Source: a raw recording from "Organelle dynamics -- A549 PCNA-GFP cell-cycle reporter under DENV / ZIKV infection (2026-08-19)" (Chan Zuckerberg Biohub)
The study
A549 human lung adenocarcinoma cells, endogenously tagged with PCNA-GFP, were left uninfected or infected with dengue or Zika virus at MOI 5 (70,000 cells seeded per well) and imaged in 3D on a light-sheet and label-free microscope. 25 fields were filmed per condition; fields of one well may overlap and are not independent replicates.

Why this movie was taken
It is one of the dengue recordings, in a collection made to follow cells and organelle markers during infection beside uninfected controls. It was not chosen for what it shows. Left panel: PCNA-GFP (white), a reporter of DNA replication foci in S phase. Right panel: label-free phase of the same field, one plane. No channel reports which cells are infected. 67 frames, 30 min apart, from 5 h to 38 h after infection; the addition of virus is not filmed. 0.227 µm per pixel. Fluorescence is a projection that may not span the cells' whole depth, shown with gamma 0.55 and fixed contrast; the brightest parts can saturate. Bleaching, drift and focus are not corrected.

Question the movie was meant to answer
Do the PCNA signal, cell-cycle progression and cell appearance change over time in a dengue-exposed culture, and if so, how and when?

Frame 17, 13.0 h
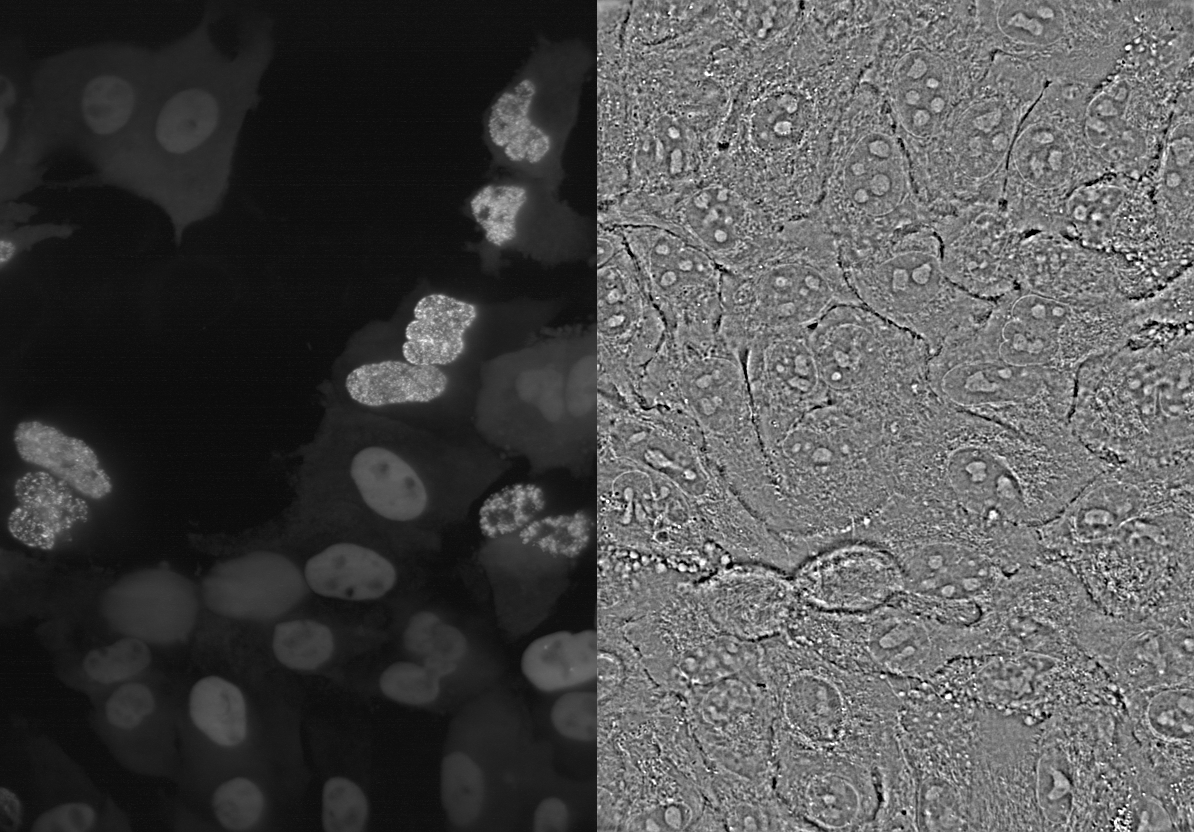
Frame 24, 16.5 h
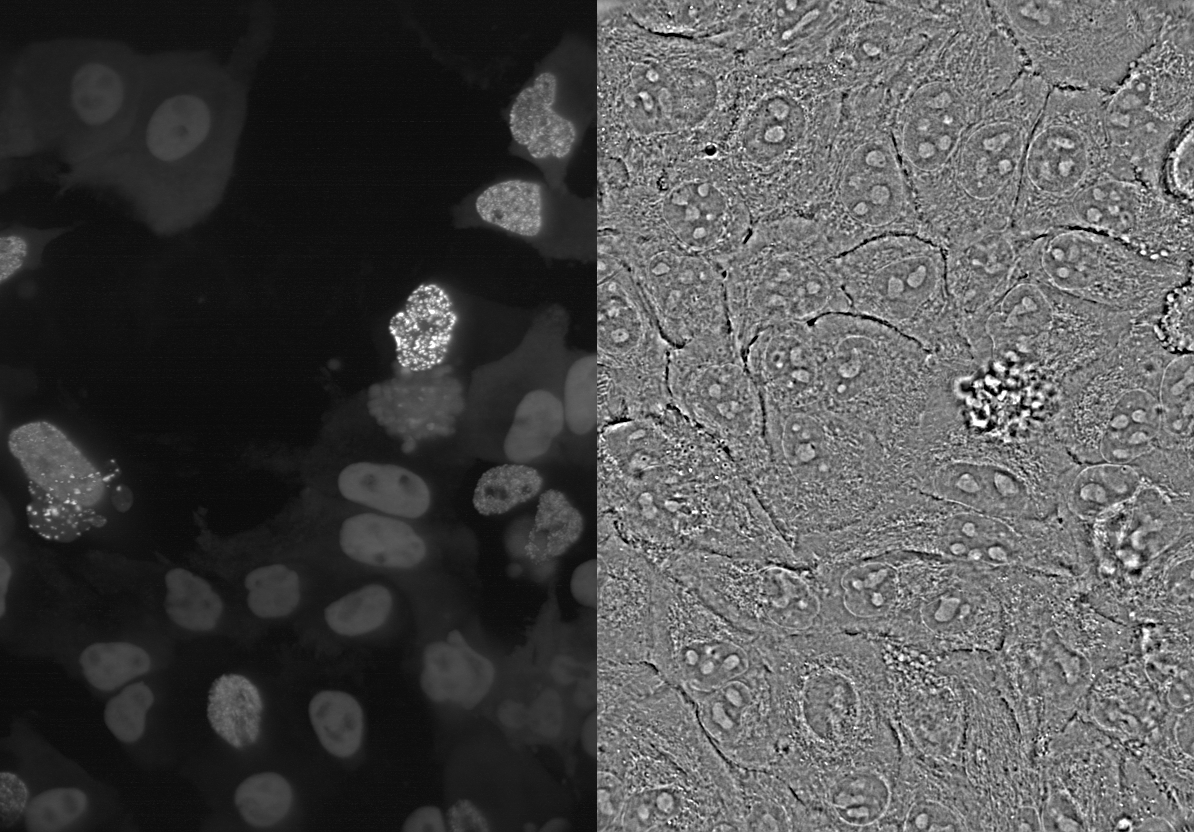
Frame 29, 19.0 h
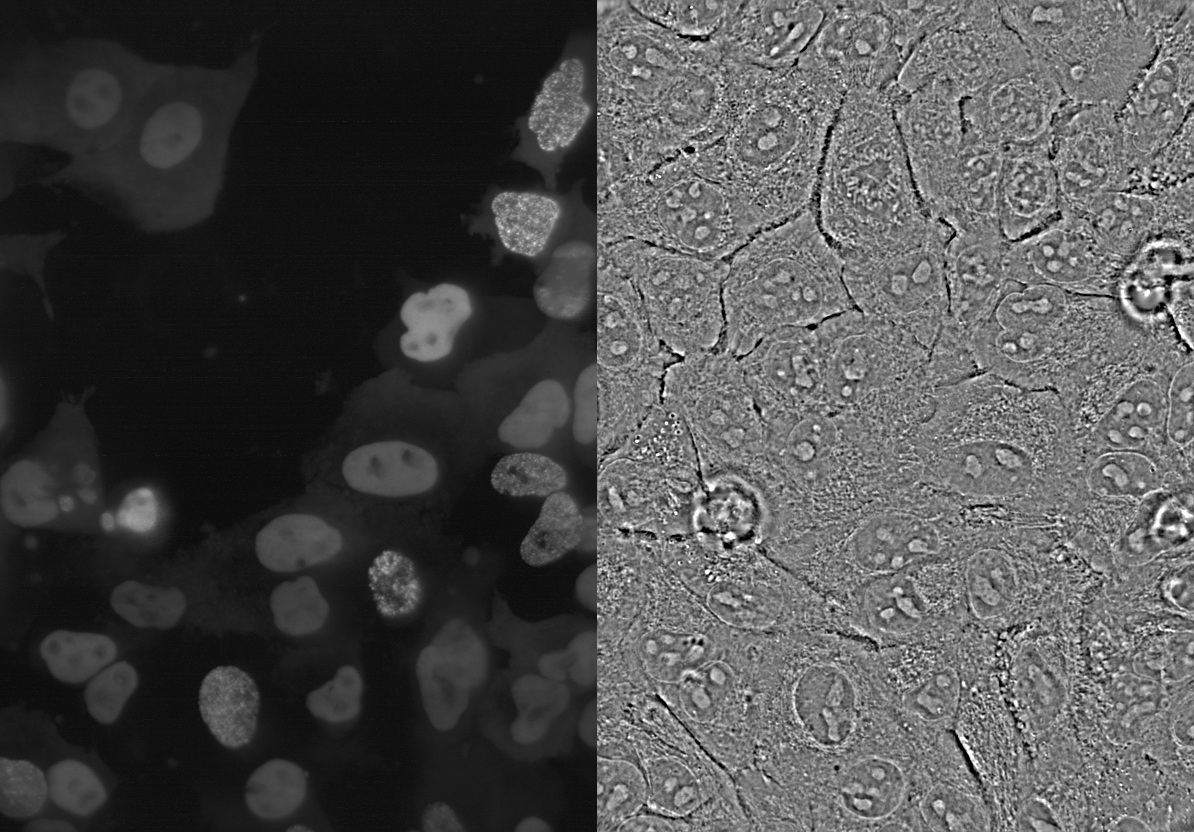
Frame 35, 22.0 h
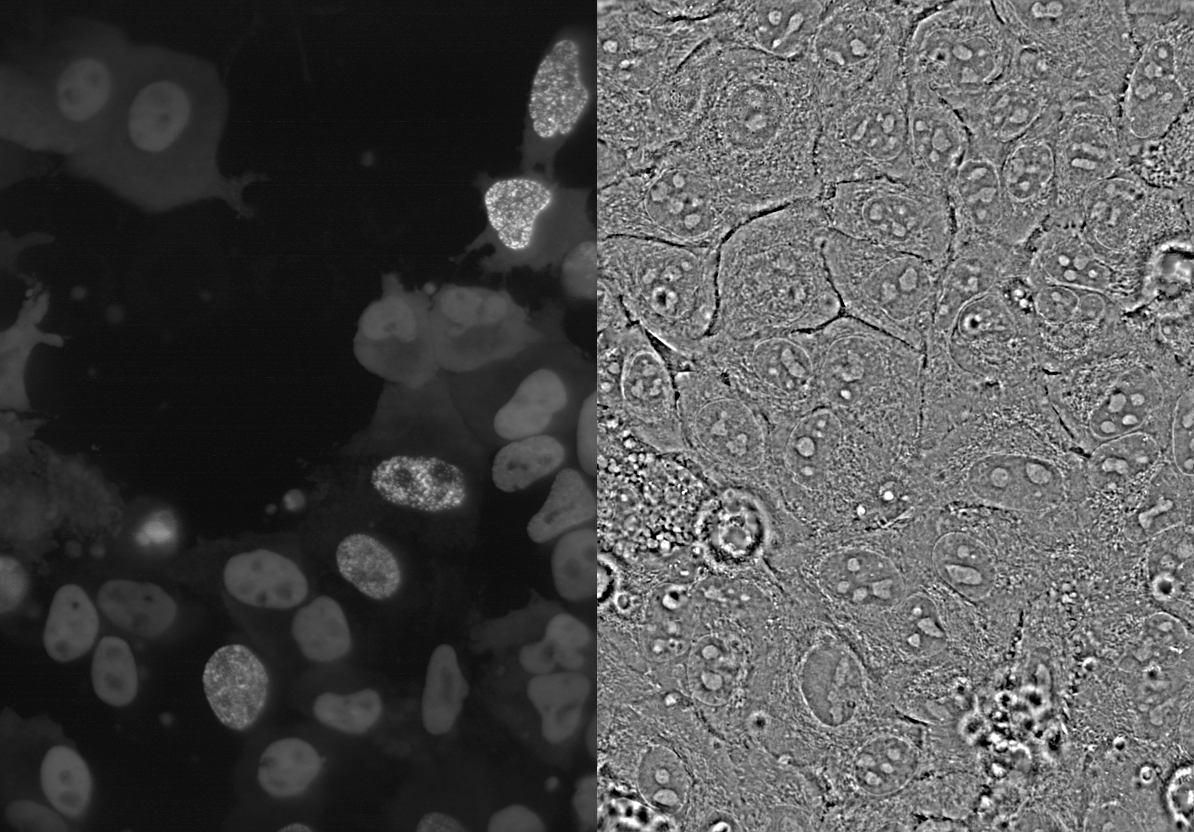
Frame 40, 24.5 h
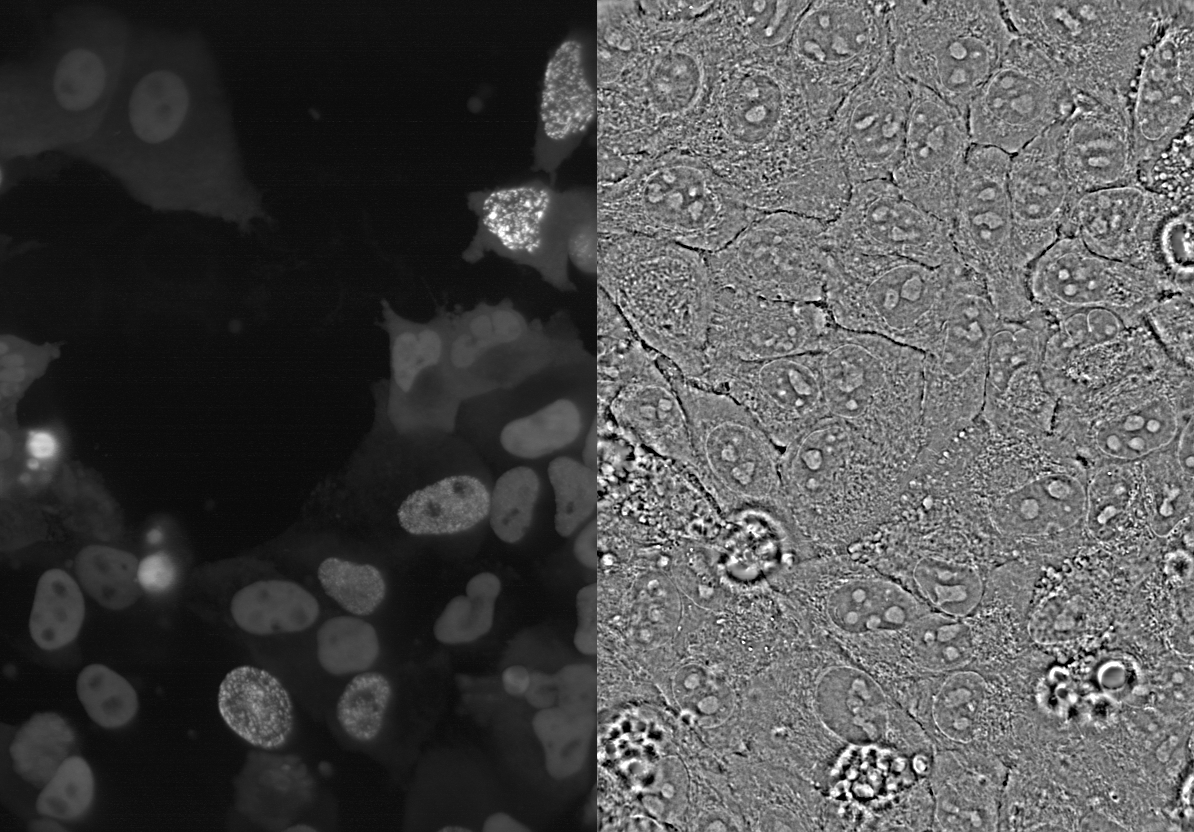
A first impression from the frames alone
S phases that fade into a persistent faint grain with no late-replication pattern. These three nuclei load PCNA strongly, then become finer and dimmer. They never gather the few large clusters that neighbours show before finishing. Weak grain remains for about 10-17 h, with no division or return to a fully smooth state. This resembles slow, low-density replication or clamps retained on DNA rather than a clean exit. Nucleotide shortage, CDK2 loss or a replication checkpoint could produce it, but none is reported here.

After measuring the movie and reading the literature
DNA copying cut short in dengue-exposed cells
In a dengue-exposed well, five nuclei began copying their DNA, lost the replication signal within about 5-8.5 hours without showing the usual late pattern, and then stayed undivided to the end of the film, but five others there reached the late pattern and a viral cause is not shown.

What is missing comes first. DNA content, EdU and an infection marker are absent, there is one well per condition, and the difference from the controls is not significant. Incomplete copying is therefore inferred, and a viral cause is untested.

A cell in S phase normally passes from many fine PCNA foci to fewer, larger late clusters, then becomes smooth (established knowledge). All three nuclei named by the first reader break this sequence. The central one loads at 21.5 h and collapses at 26.5 h; the right-hand pair loads at 12 h and collapses at 20-21 h. None shows late clusters, divides or dies by 38 h. Their grain does not rise before exit, as it does in traced uninfected nuclei. A neighbour kept strong foci while the pair faded, so focus is not the cause.

The 'persistent grain' needs correcting. In the central nucleus it fell to baseline, then returned at about 30.5-34.5 h. In the pair it is marginal: two of ten smooth reference nuclei score as high. A faded nucleus in dengue field 0008 also regrained and lost it again. Weak loading that comes and goes fits better than one long slow S phase.

Counting limits the claim. Five nuclei in two fields of one dengue well faded and survived; five S phases there reached late clusters. In two tracked uninfected fields six reached late clusters and none clearly faded, with one unclear case. That gives p of about 0.06, or 0.09 if the pair is one event. The Zika field does not help: its one fading nucleus grew like a completed S phase and ended smooth.

Total PCNA supports an unfinished S phase: about 1.1 and 0.7 of the starting value in the two well-outlined faders, against about 1.4 or more in nuclei that reached late S. Area alone does not, because three dengue nuclei that reached late S also grew little.

My reading is that the faded nuclei left or stalled in S before finishing (about 70%). That virus caused it is about 45%; crowding or a well effect remains open, since the main field is denser than the controls. Checkpoint, nucleotide shortage, interferon or loss of kinase activity are all untested.

The nearest paper I opened (PMC9606669) studies Zika in A549 without an S-phase result in the passages returned. S arrest is known for other viruses (PMC9937006, abstract only). What would be new is this single-cell course under dengue. DNA content with EdU and an infection stain on the same tracked nuclei would decide: 2N-4N supports aborted S, 4N refutes it.

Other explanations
1. Slow, low-density replication for 10-17 h (first reader's favoured form), about 15%. For: weak spots persist or recur. Against: collapse over about 1 h, near-baseline grain, no pattern progression. Uninfected event 29 shows a true slow S (about 25 h) with strong foci and late clusters.
2. S finished and late clusters were missed (30-min sampling, or outside the projected depth), about 12%. For: the projection may be partial. Against: no pre-exit rise in the per-frame traces, three of three named nuclei would have to be missed, and total PCNA did not rise.
3. Residual grain is texture or noise, not bound clamps: about 40% for the pair, 10% for the central nucleus.
4. Cause is crowding, a well effect, light, or ordinary variation, not virus: about 55%. For: one well per condition; main has about 24-33 segmented nuclei per frame against 12-20 in the uninfected fields; the count difference is not significant. The Zika field is sparse, but its case is equivocal, so it does not answer this.
5. Dying cells. Applies to other fading nuclei (events 2, 6 and probably 3; Zika 42); not to the five counted.
6. The pair is one binucleate cell or sisters: synchronous loading and fading favour it; phase does not settle it.

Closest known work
OPENED, passages only. PMC9606669 is the nearest: Zika in A549, DNA-PKcs restricts spread; it cites Zika-induced DNA breaks in neural progenitors and DNA-PK relocation in dengue. Same cell line and virus family; the passages returned contain no S-phase or PCNA result. PMC5464964: endogenous PCNA as a live cell-cycle reporter; same tool, no virus, no aborted S in the passages returned.
NOT OPENED, search listing only. PMC9937006: a coronavirus (IBV) arrests cells in S through DNA polymerase delta and ATR/Chk1; same outcome class, another virus, not a PCNA movie. PMC13645362: HSV-2 induces S entry then S arrest. PMC3447815: live PCNA separates early, mid and late S. PMC3966871: proteomics of dengue-infected A549. PMC2714077 and PMC5487892: checkpoint or dNTP shortage slows S, no virus.
LEFT AS NEW, if real: the single-cell course (load, fade without late clusters, long survival, weak reloading) in a dengue-exposed culture.

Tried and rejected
TESTS THE CLAIM NEEDS AND DOES NOT HAVE: DNA content or EdU, an infection marker, independent wells, density-matched controls (none available here); blinded scoring and tracking of the third uninfected field (possible, not run; tool calls spent).
MEASURED AGAINST MY READING: 5 dengue S phases reached late clusters; event 8 then kept a few foci for 8 h or more. Uninfected event 33 ended as an unclear blob without obvious late clusters, and many control S phases were cut off by the film's end or track loss. Event 32 still had a few foci at frame 67, so its exit was not fully seen. Dengue events 0, 1 and 10 reached late S with area x1.0-1.16; event 9 grew x1.4 without late clusters. Zika event 40 grew x1.7-1.8 in area and ended smooth; another Zika nucleus kept strong foci late and was nearly smooth at frame 67, as in an ordinary exit. Two smooth reference nuclei matched the pair's spot count.
CHECKS: focus (neighbour kept foci); saturation 0.02% of pixels or less; bleaching (loss is abrupt and cell-specific). First segmentation split touching nuclei and was replaced; the pair stays imperfect. The onset list holds false hits (event 15 is debris). Outcomes were judged by eye, unblinded.
PROJECTION AND EXCERPTING: all 67 frames were measured, but many were viewed only as samples. A partial-depth projection could hide late clusters or alter area and totals; resizing, gamma and video compression could alter weak grain. They are unlikely to make the abrupt, cell-specific collapse.

